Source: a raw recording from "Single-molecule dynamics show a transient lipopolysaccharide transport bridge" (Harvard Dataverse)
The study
The authors film single dye-labelled subunits (LptA, B, C, D or E) of the machine that carries LPS from the inner to the outer membrane of bacteria, inferred to be live Escherichia coli. The collection has fast recordings for tracking, slower ones for spot lifetimes, and some with altered Lpt proteins or LpxC inhibition.

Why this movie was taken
It is one of several lifetime recordings of LptB in untreated cells, made so that many spots can be pooled. Grey is labelled LptB, the cytoplasmic ATPase of the inner-membrane complex; tag and dye are unknown. TIRF lights only the side of each cell next to the coverslip. Cell outlines are not shown. No stimulus is recorded. 150 frames, 0.50 s apart, 0 to 74.8 s: the start of a 400-frame, 200 s recording. The view is a spot-rich 30.7 µm crop of an 82 µm field, 0.080 µm per pixel, smoothed, with a static background subtracted and fixed contrast (brightest objects saturate); no bleach or drift correction. Spots are diffraction-limited and can also vanish by bleaching, blinking or leaving the lit zone; some may be dye on the glass. Brightness and spot counts are not comparable between movies.

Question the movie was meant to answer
How long do individual LptB spots stay visible at one place, and how do they appear, move and disappear?

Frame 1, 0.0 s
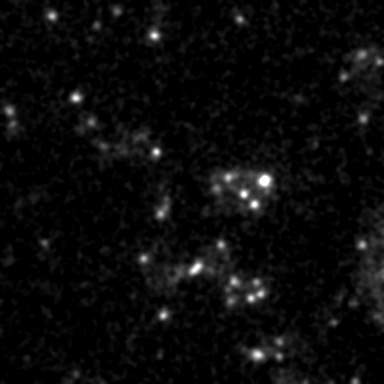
LptB is the cytoplasmic ATPase of the LPS exporter. From other work, two LptB subunits sit beneath LptF and LptG, with LptC alongside. ATP binding is thought to collapse the LptFG cavity and push LPS out of the inner membrane, and hydrolysis to reset it [PMC6703430]; LPS then travels along a periplasmic bridge of LptC, LptA and the LptD N-terminal region to LptDE, which inserts it in the outer membrane [PMC8727689]. An inner-membrane complex docked to a bridge should be held nearly still, whereas an undocked one should diffuse. How long a labelled LptB stays in place therefore probes bridge stability, although bleaching or blinking can end a spot first.

At the start, many LptB molecules are already confined enough to give compact spots within the exposure. Several group in hazy patches up to about 5 by 3 µm, too wide for one E. coli and so probably several rods lying together; the haze may be fast-moving or out-of-focus LptB, or cell autofluorescence. The brightest spot probably holds several dyes, perhaps both LptB copies of one complex or neighbouring complexes, and the elongated one is probably two close emitters or one moving molecule. Isolated spots without haze could be sparsely labelled cells or dye on the glass. One frame cannot yet separate docked from slowly moving LptB.

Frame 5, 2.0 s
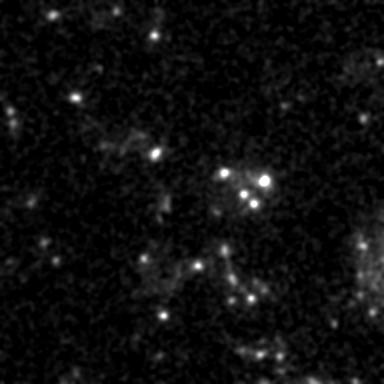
LptB is behaving as at least two populations. Some molecules are held: in the central group, the brightest spot and two neighbours stay in place for all 2 s, as expected for complexes docked to a bridge, although dye stuck to the glass would look the same. Others move: a fourth spot in that group blurs, then sharpens about half a micrometre away by 2.0 s, so a diffusing LptB probably became confined there, unless a second molecule replaced the first.

The elongated spot is now better read as two close emitters, because it resolves into two peaks and one vanishes between 1.0 and 1.5 s while its partner stays put. Such an abrupt loss fits bleaching or blinking, or fast release. Two spots in the cluster below also fade, while one at the end of a hazy patch brightens and elongates, probably as a second LptB arrives. Haze that redistributes between frames suggests that at least part of it is mobile LptB.

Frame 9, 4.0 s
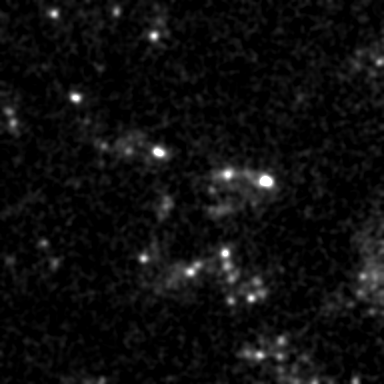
Some of the confined LptB molecules are lost over this interval, while others stay held. In the central group, the two lower spots of the foursome go one after the other: one dims by 2.5 s and is nearly gone at 3.0 s, while its neighbour stays put until 3.0 s and is lost by 3.5 s, leaving only haze. Because they end separately, a shift of the cells out of the lit zone is unlikely. Bleaching, or undocking followed by fast diffusion, fits better, but the haze cannot show which. The brightest spot persists, and its left neighbour dims at 3.0 s and recovers, suggesting blinking or exchange.

LptB also becomes newly confined. In the cluster below, a blurred spot sharpens by 2.5 s and then holds its place, probably a molecule that slowed or docked. Beside it, a steady spot becomes two unequal peaks at 4.0 s, with the brighter about 0.8 µm away where haze lay earlier: either a second LptB settled there or the first moved during the exposure.

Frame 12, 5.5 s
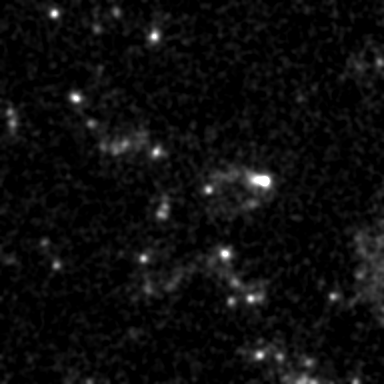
Confined LptB is turning over by more than one route. In the lower cluster, the two peaks that split at 4.0 s both disappear by 4.5 s, leaving haze. Their joint loss favours one moving LptB over two settled molecules, though two separate losses remain possible. At the end of the upper-left patch, by contrast, the LptB spot that had brightened by 2.0 s drops back by 4.5 s to about its starting level and holds its place. The second LptB probably bleached or left, while the first stayed.

In the central group, the left neighbour fades by 5.0 s, while LptB sharpens about 2 µm away over an earlier faint focus and stays there through 5.5 s. This could be a newly slowed molecule or an unblinking dye. The brightest spot persists and gains a lobe by 5.5 s, suggesting another LptB beside it. The haze here resolves into strips less than 1 µm wide along the upper and lower edges, so the group is several adjacent rods and its spots need not share a cell.

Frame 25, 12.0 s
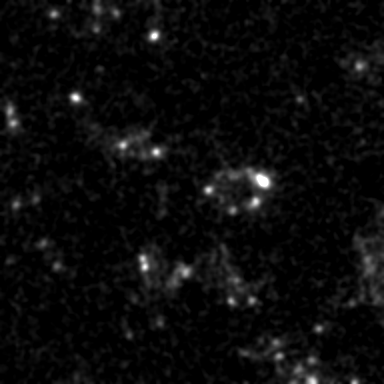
LptB now separates more clearly into brief and long stays. In the central group, a molecule becomes confined along the upper haze by 6.5 s, remains at 7.5 s and is gone by 9.0 s. That is compatible with diffusing LptB pausing without lasting docking, or with bleaching. In contrast, the brightest spot, the left spot that settled at 5.0 s and two compact spots near the upper-left patch persist to 12.0 s without drifting. Stable bridges could hold these, though glass-bound dye remains possible for isolated spots. The brightest site divides into two peaks at 9.0 s, then changes its axis, supporting several emitters with local movement or exchange.

In the lower cluster, a bright spot held since 2.5 s is lost between 7.0 and 7.5 s. Another LptB already shines about 1.7 µm away at 7.0 s, while the first is still there, so these are probably two molecules, one ending as the other arrives, rather than one jumping. Nearby, a spot held since the start gains a neighbour about 0.6 µm away by 11.0 s, and both remain at 12.0 s, as if another LptB has settled there.

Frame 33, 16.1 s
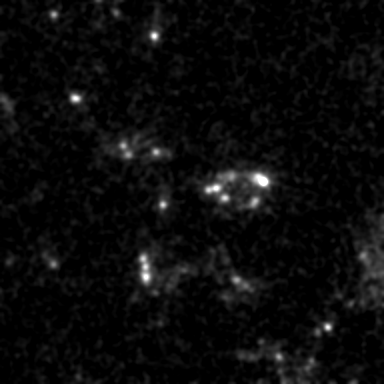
LptB continues to switch between mobile and confined states, and the clearest case is in the lower cluster. The pair that formed by 11.0 s holds its place. An emitter appears below it by 13.6 s and shifts and elongates at 14.1 s. At 15.1 s a weaker focus remains near the start while a brighter one lies over 1 µm away, and only the latter, beside the pair, is left at 15.6 and 16.1 s. One complex may have moved during the 15.1 s exposure and slowed beside two held ones, but two separate emitters fit as well. Farther right, two spots held since the start are gone by 13.6 s.

In the central group, the lower spot peaks by 13.6 s and is lost by 14.1 s, as a faint focus about 1.1 µm away brightens. That focus is missing at 15.6 s but returns near the same place at 16.1 s, suggesting blinking or rebinding. The brightest site loses its lobe, then regains it, probably by exchange or blinking within a persistent group. Between the clusters, LptB sharpens within earlier haze at 16.1 s, too recently to call docked.

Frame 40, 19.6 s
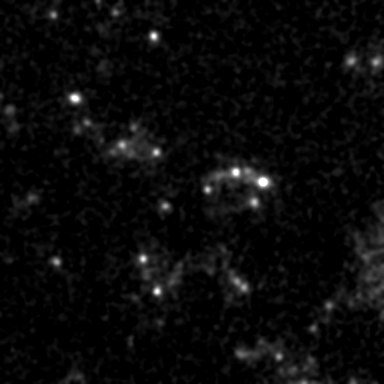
LptB shows a mobile-to-held transition most clearly in the lower cluster. The molecule that had slowed beside the held pair is lost by 16.6 s, while an LptB spot appears about 1.4 µm away and stays there through 19.6 s. This is almost the same place that held LptB until about 15 s. The same complex may have gone back and docked, although a separate arrival, or a dye that blinked off there, is plausible. Of the held pair, one member disappears between 17.1 and 18.6 s while the other remains, so bleaching or release ended one stay without the cell moving away.

In the central group, the brightest site loses its lobe again. A focus flickers along the upper edge of that cell until 17.6 s; the one that settles at 18.1 s and sharpens lies beyond a dip in the haze, probably in the neighbouring rod, so it is more likely a separate LptB than one that left the bright site. The inner left spots vanish by 19.6 s. Between the clusters, the recent LptB spot dims, blurs and partly returns near the same place, suggesting weak confinement or blinking rather than secure docking.

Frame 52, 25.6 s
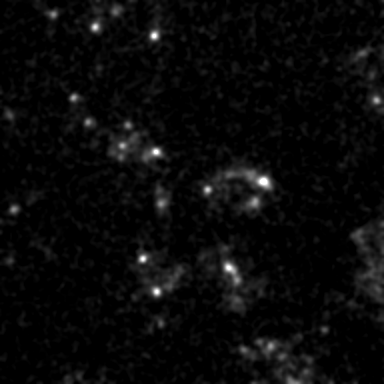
LptB shows its held and mobile states side by side. In the lower cluster, both spots stay in place throughout; the one seen by 16.6 s has now lasted about 9 s, so docking is more plausible for it than a brief pause. In the patch to its right, LptB keeps rearranging: different sites sharpen at 20.6 and 21.6 s, several weak foci follow, and a bright elongated spot forms by 25.1 s. The earlier foci fit undocked complexes slowing briefly; the last is too recent to judge.

In the central group, the upper-edge LptB that settled at 18.1 s is lost by 20.6 s, while the brightest, left and lower sites persist; the left one has now stayed for about 20 s. Between the clusters, two foci about 1.3 µm apart coexist at 24.6 s, so at least two LptB emitters probably explain the earlier dimming and return there. The brightest upper-left spot drops abruptly by 25.6 s almost in place, probably as one of its dyes bleaches. Most spots dim together at 22.6 s, probably a brief focus or illumination change, so that dip is not release.

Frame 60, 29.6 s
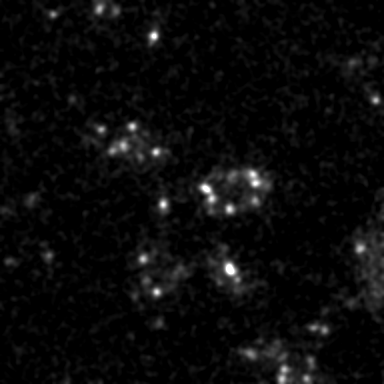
LptB is confined at more sites in the central group by the end of this interval, even though its longest-lived bright site has just broken up. That site falls to haze between 25.6 and 26.1 s. LptB becomes bright again at 28.1 s about 0.5 µm away in the same cell, and two peaks roughly 0.7 µm apart follow by 29.1 s. If the site held several dyes, simultaneous bleaching is unlikely, so local movement or release and recapture fits better, though new arrivals are possible. The left site persists and gains a neighbour by 29.1 s, while a lower focus returns and sharpens by 29.6 s. Held spots elsewhere do not all brighten, which argues against refocusing.

Between the clusters, LptB sharpens by 27.1 s and stays put for over 2 s, so it is confined for now. Both lower-cluster spots also remain. In the patch to their right, two foci last under 2 s, but one bright LptB site persists for 4 s, so longer and shorter stays occur there together. The upper-left spot that dropped at 25.6 s fades to a faint focus by 27.6 s, as successive bleaching or blinking could produce.

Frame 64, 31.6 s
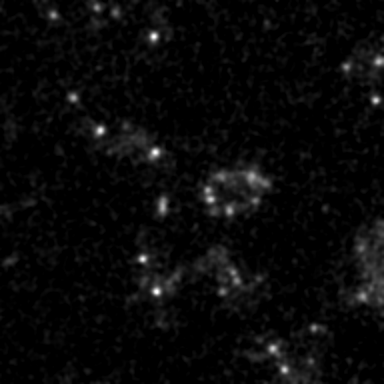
LptB loses its brightest site in the patch beside the lower cluster, and this time the molecules may have been caught leaving. The site holds until 30.1 s; at 30.6 s an elongated signal lies about 1 µm away, and only haze remains there by 31.1 s. Release followed by diffusion fits this sequence better than bleaching alone, though a separate arrival is possible. Two weaker LptB foci stay near the old site, so the cell did not leave the lit zone.

In the central group, the left site resolves into close emitters; the outer one is lost by 31.1 s while two others stay, so neighbouring stays end independently. The lower focus fades and returns, suggesting blinking or rebinding. In the upper-left hazy patch, two inner foci disappear in succession, one after about 27 s in place, while the end spots persist. The isolated spot above flashes back at 31.6 s, so its earlier fading was partly blinking.

Between the clusters, LptB repeatedly splits, elongates and sharpens, so its confinement there has ended or gives way to exchange. Both lower-cluster spots remain, one now for about 15 s, strengthening the case for docking.

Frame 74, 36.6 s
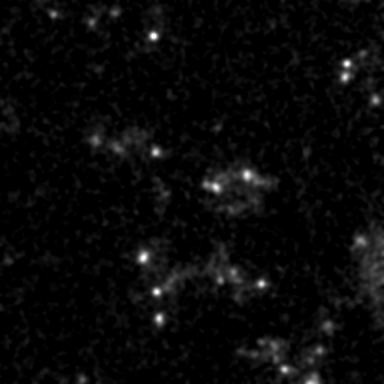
Held LptB is released or bleached at several sites while mobile LptB is captured at others. Between the clusters, the elongated LptB signal contracts into one bright spot by 34.1 s but is almost gone at 35.1 s. Sharpening there therefore marked only a brief pause, or two emitters converging before loss.

In the central group, LptB along the upper edge blurs into a band by 32.6 s, as expected for diffusing complexes, then a compact spot re-forms by 35.6 s and brightens. The left LptB holds until 35.1 s, about 30 s after it settled, then elongates and peaks about 0.9 µm inward by 36.6 s with a weaker focus left behind, suggesting a short move or an arrival beside it. The lower focus fades to haze.

One end spot of the upper-left hazy patch disperses after 33.6 s while the other stays. Below the lower cluster, LptB sharpens from faint haze by 36.1 s and holds, probably a new capture. Both held spots above persist, the lower now for about 20 s and the upper since the clip began, so long stays and rapid exchange coexist there.

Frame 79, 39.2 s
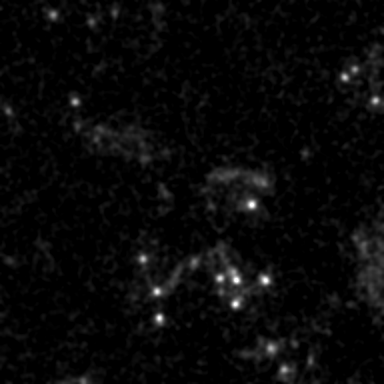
LptB in the central group leaves the confined state at its older sites and is caught at a new one. The upper-edge spot spreads by 37.7 s into a band about 5 µm long that dips in the middle, as expected for LptB diffusing within each exposure in two rods lying end to end. The left site is lost by 38.2 s as two foci appear along the lower edge; one sharpens by 38.7 s and remains at 39.2 s, too briefly to tell docking from a pause.

The patch to the right of the lower cluster gains held LptB: one site brightens by 37.1 s and persists, its right-hand spot shifts about 0.4 µm and settles, and another forms by 39.2 s. Both long-held spots and the one captured below them stay put; the upper returns to its earlier level after brightening at 36.1-36.6 s, so a second LptB may have visited briefly and no lasting loss is needed.

The remaining end spot of the upper-left hazy patch is lost by 37.1 s, leaving only haze there. An isolated bright spot above it fades by 37.7 s. Both had stayed since the start. Release or bleaching could explain either loss, and spots that hold elsewhere exclude a general dimming.

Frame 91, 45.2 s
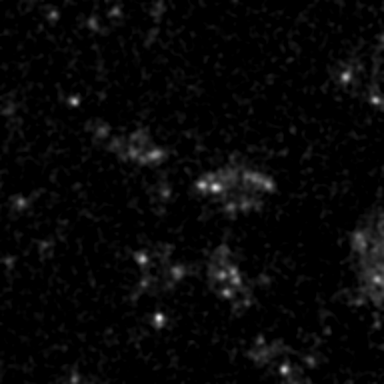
Long LptB stays are now ending or flickering, while shorter ones keep forming. In the lower cluster, the lower of the two long-held sites fades from 40.2 s and is nearly gone by 42.2 s, by bleaching or release after about 25 s. The upper site, occupied since the start, is dark from 41.7 to 43.2 s but bright again in place by 43.7 s, as a blinking dye or a prompt recapture would be. The spot below them persists.

Between this cluster and the patch to its right, LptB shifts about 0.6 µm, sharpens by 41.2 s, stays through 42.2 s and is lost by 42.7 s, as a diffusing complex briefly caught would. That patch's right-hand spot ends between 43.7 and 44.2 s while neighbours remain, so the cell did not leave the lit zone.

The central group's new lower-edge spot dims at 39.7 s and is gone by 40.2 s, so it was probably a brief pause, not docking. From 41.7 to 43.2 s this group shows only haze, with little held LptB. New foci appear on the lower edge at 44.2 s but fade, while two along the left end brighten by 45.2 s.

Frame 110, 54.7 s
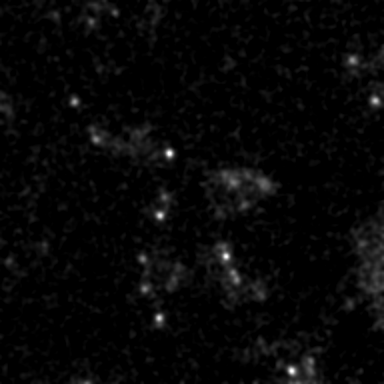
LptB stays now differ between cells: a few sites keep it for many seconds, while the central group holds it only briefly in this interval. That group's left-end spots are lost by 46.2 s, and a bright focus that forms there at 47.2 s is gone by 50.2 s. Two sites about 2.7 µm apart then brighten strongly at 50.7 s, stay about 2 s and fall to weak foci by 53.2 s. They lie far enough apart to belong to neighbouring rods, so their near-joint gain and loss may be coincidence rather than one complex shared between them.

In the lower cluster, LptB is held at a new place about 1 µm from the lost lower site. By 51.7 s it is two peaks; one stays while the other moves about 0.4 µm away and is lost by 54.2 s. The upper site persists, and the spot captured below has lasted about 18 s, strengthening the case for docking. A close pair in the patch to the right also stays in place.

Between the clusters, LptB shifts back and forth over about 1 µm along a single rod some 2.6 µm long, as expected for undocked complexes or alternating emitters.

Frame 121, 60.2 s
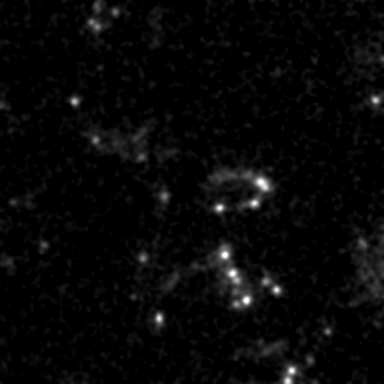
LptB is now caught along the edges of the central group, where several foci outlast most recent ones there. A left lower-edge focus forms by 55.2 s, then dims and brightens twice in place, suggesting blinking or rebinding. A right-end focus is bright from 57.2 to 60.2 s. The right lower-edge focus appears at 57.2 s but hops about 0.8 µm along the edge and back, so it is loosely confined or is two emitters. At 60.2 s LptB outlines a loop with a dark interior, as separate adjacent rods around a gap would.

The patch right of the lower cluster also gains LptB: an isolated focus at its right appears by 56.2 s and persists, and a close pair forms along its lower edge by 57.2 s. Its upper site, bright since 54.7 s, stays. Meanwhile, the spot at the right end of the upper-left patch and the brighter one between the clusters vanish by 57.2 s, so refocusing is unlikely to explain the gains; a second LptB in that single rod holds its place. In the lower cluster, the lower focus is lost by 55.2 s and weaker ones nearby by 58.2 s, while the spot below has lasted about 24 s, consistent with docking.

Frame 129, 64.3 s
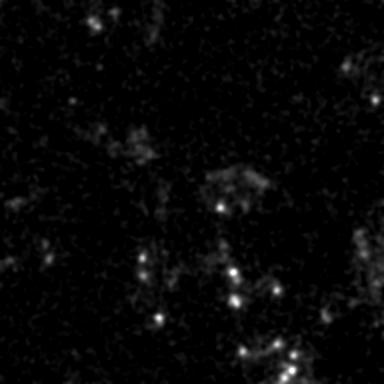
LptB largely returns to its mobile state in the central group, so most of the capture seen along its edges was short-lived. The right lower-edge focus is lost by 61.2 s. The bright right-end focus collapses into the hazy band by 62.2 s, then returns only briefly at 63.8 s, consistent with release and recapture, or blinking. The left lower-edge focus stays put. A second LptB sits 0.5-0.7 µm beside it at 61.7-62.2 s and then is lost, probably a brief pause by a moving complex.

In the patch right of the lower cluster, the uppermost site ends between 62.8 and 63.3 s after about 9 s, while the close pair in its middle persists. Between the clusters, the LptB that had stayed in one place in the single rod for about 10 s is gone by 64.3 s. The long-held spot below the lower cluster has now lasted about 28 s.

Farther below, new foci appear in the LptB haze from 61.7 s on beside older ones, so capture continues there. An isolated upper-left spot dims in place without surrounding haze, fitting bleaching, possibly of dye on the glass.

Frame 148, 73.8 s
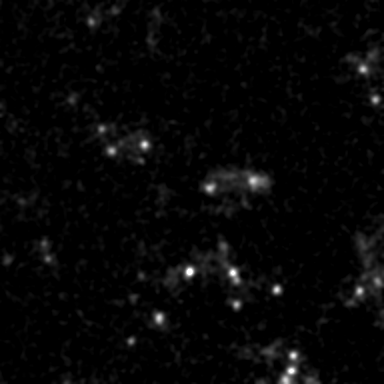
LptB loses its longest-occupied site in the lower cluster while being captured anew nearby. The upper site, occupied since the start apart from a dark spell of about 2 s, is gone with its recent lower neighbour by 64.8 s. The spot below them stays put, now for about 37 s, so a general loss of focus is unlikely. Bleaching or release fits, though a local tilt of that cell is possible.

Toward the patch to the right, LptB appears by 68.8 s, moves back and forth by up to 0.6 µm, then brightens and stops by 71.3 s, as expected for a complex slowing into confinement. That patch's close pair persists. Its lower spot drops sharply by 65.8 s but keeps a weaker focus nearby, probably as one of several emitters is lost.

In the central group, the left lower-edge focus ends by 65.8 s after about 10 s. Two bright foci present then are gone by 67.3 s; LptB sharpens at the left end from 70.8 s. The upper-left hazy patch regains three compact foci by 73.8 s, so its mobile LptB can still be caught.

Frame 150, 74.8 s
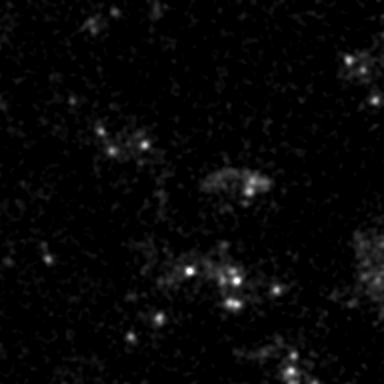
LptB ends the clip still switching between held and mobile states, most clearly in the patch to the right of the lower cluster. The two sites of its close pair stay put but swap brightness: the lower one becomes the brighter by 74.8 s, and a weaker third focus appears about 1 µm away. Exchange between neighbouring sites, or blinking and new arrival, could explain this. The single spot below gains a neighbour about 0.5 µm away at 74.3 s, and both are bright at 74.8 s, so a second LptB has probably just been captured.

In the central group, the left-end LptB dims and disperses into haze after about 4 s. The right focus brightens, then weakens as a focus appears about 1 µm inward, suggesting release and a short move, or a separate arrival.

The LptB that stopped by 72.3 s remains in place, as does the spot below the lower cluster, now for about 38 s. That stay is cut off by the end of the clip, so its lifetime is only a minimum.

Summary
From other work, LptB sits beneath LptFG as the ATPase that drives LPS out of the inner membrane and along the LptC-LptA-LptD bridge. A complex docked to a bridge should be nearly still, and an undocked one should diffuse. Here LptB appears in both held and mobile states throughout. At 0 s, compact spots sit in and around haze, which averages into rods about 0.8 µm wide, so most groups are several adjacent cells. Over the next 30 s, some LptB stays fixed while nearby molecules move, sharpen, split or vanish. The central group's brightest site breaks up between 25.6 and 26.1 s, and LptB spreads into a band along two end-to-end rods by 37.7 s. In the lower cluster, one site is occupied from 0 to 64.3 s apart from about 2 s, another from 16.6 s fades from 40.2 s, and a spot captured by 36.1 s remains at 74.8 s. New foci form to the end, although total signal falls by about half, probably mainly by bleaching. Docking is inferred from stillness, because neither bridge nor LPS is labelled.

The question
This movie answers partly. Most LptB spots last a second or less; only about 7% of those followed stay 5 s or longer (8% in a second LptB recording). Longer stays include about 10 s (left lower edge, 55.2-65.3 s), 30 s (central left site, 5.0-35.1 s), over 38 s (36.1-74.8 s) and about 50 s at the right edge of the view (24.1-74.8 s), the last two cut off by the clip. Held spots wander only about 0.03-0.05 µm. LptB appears by sharpening from haze, sometimes after shifting about 0.6 µm (68.8-71.3 s), or by abrupt arrival. It ends by abrupt loss in place, stepwise dimming (25.6 s) or apparent departure (30.1-31.1 s). The movie does not give true docking lifetimes: bleaching, blinking and neighbouring emitters mix with release, spots present at 0 s began earlier, and some isolated ones may be dye on the glass.

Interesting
1. LptB returns to the same places. New stays begin within 0.12 µm of one that ended at least 5 s earlier about five times as often as expected if positions were scattered within the local haze (22 against about 4). Right of the lower cluster, a close pair of sites is occupied almost continuously from about 25 s to 74.8 s. Lasting bridges or LptDE sites could recapture LptB, but long blinks or preferred places in the cell could look the same. Confidence: moderate for the reuse, low for its cause. Test: two-colour imaging with LptD, and fixed-cell blinking controls.

2. LptB in one isolated rod between the clusters, about 2.6 µm long, shows both states without neighbours to confuse them: foci shift by over 1 µm along it (47-53 s), then one stays at a fixed place from 53.7 to 63.8 s while another beside it comes and goes. Confidence: moderate for two behaviours in one cell, low that the stay is docking. Test: add a membrane stain and repeat with a bridge-disrupting mutant.

3. The brightest isolated upper-left spot is probably at least two emitters in turn: it steps down at 25.6 s, flickers and goes dark by about 33 s, and LptB appears roughly 0.2-0.3 µm away by 36.6 s. The offset is therefore not one molecule moving, and dye on the glass remains possible for either. Confidence: moderate. Test: fiducial beads and unlabelled cells exposed to dye.

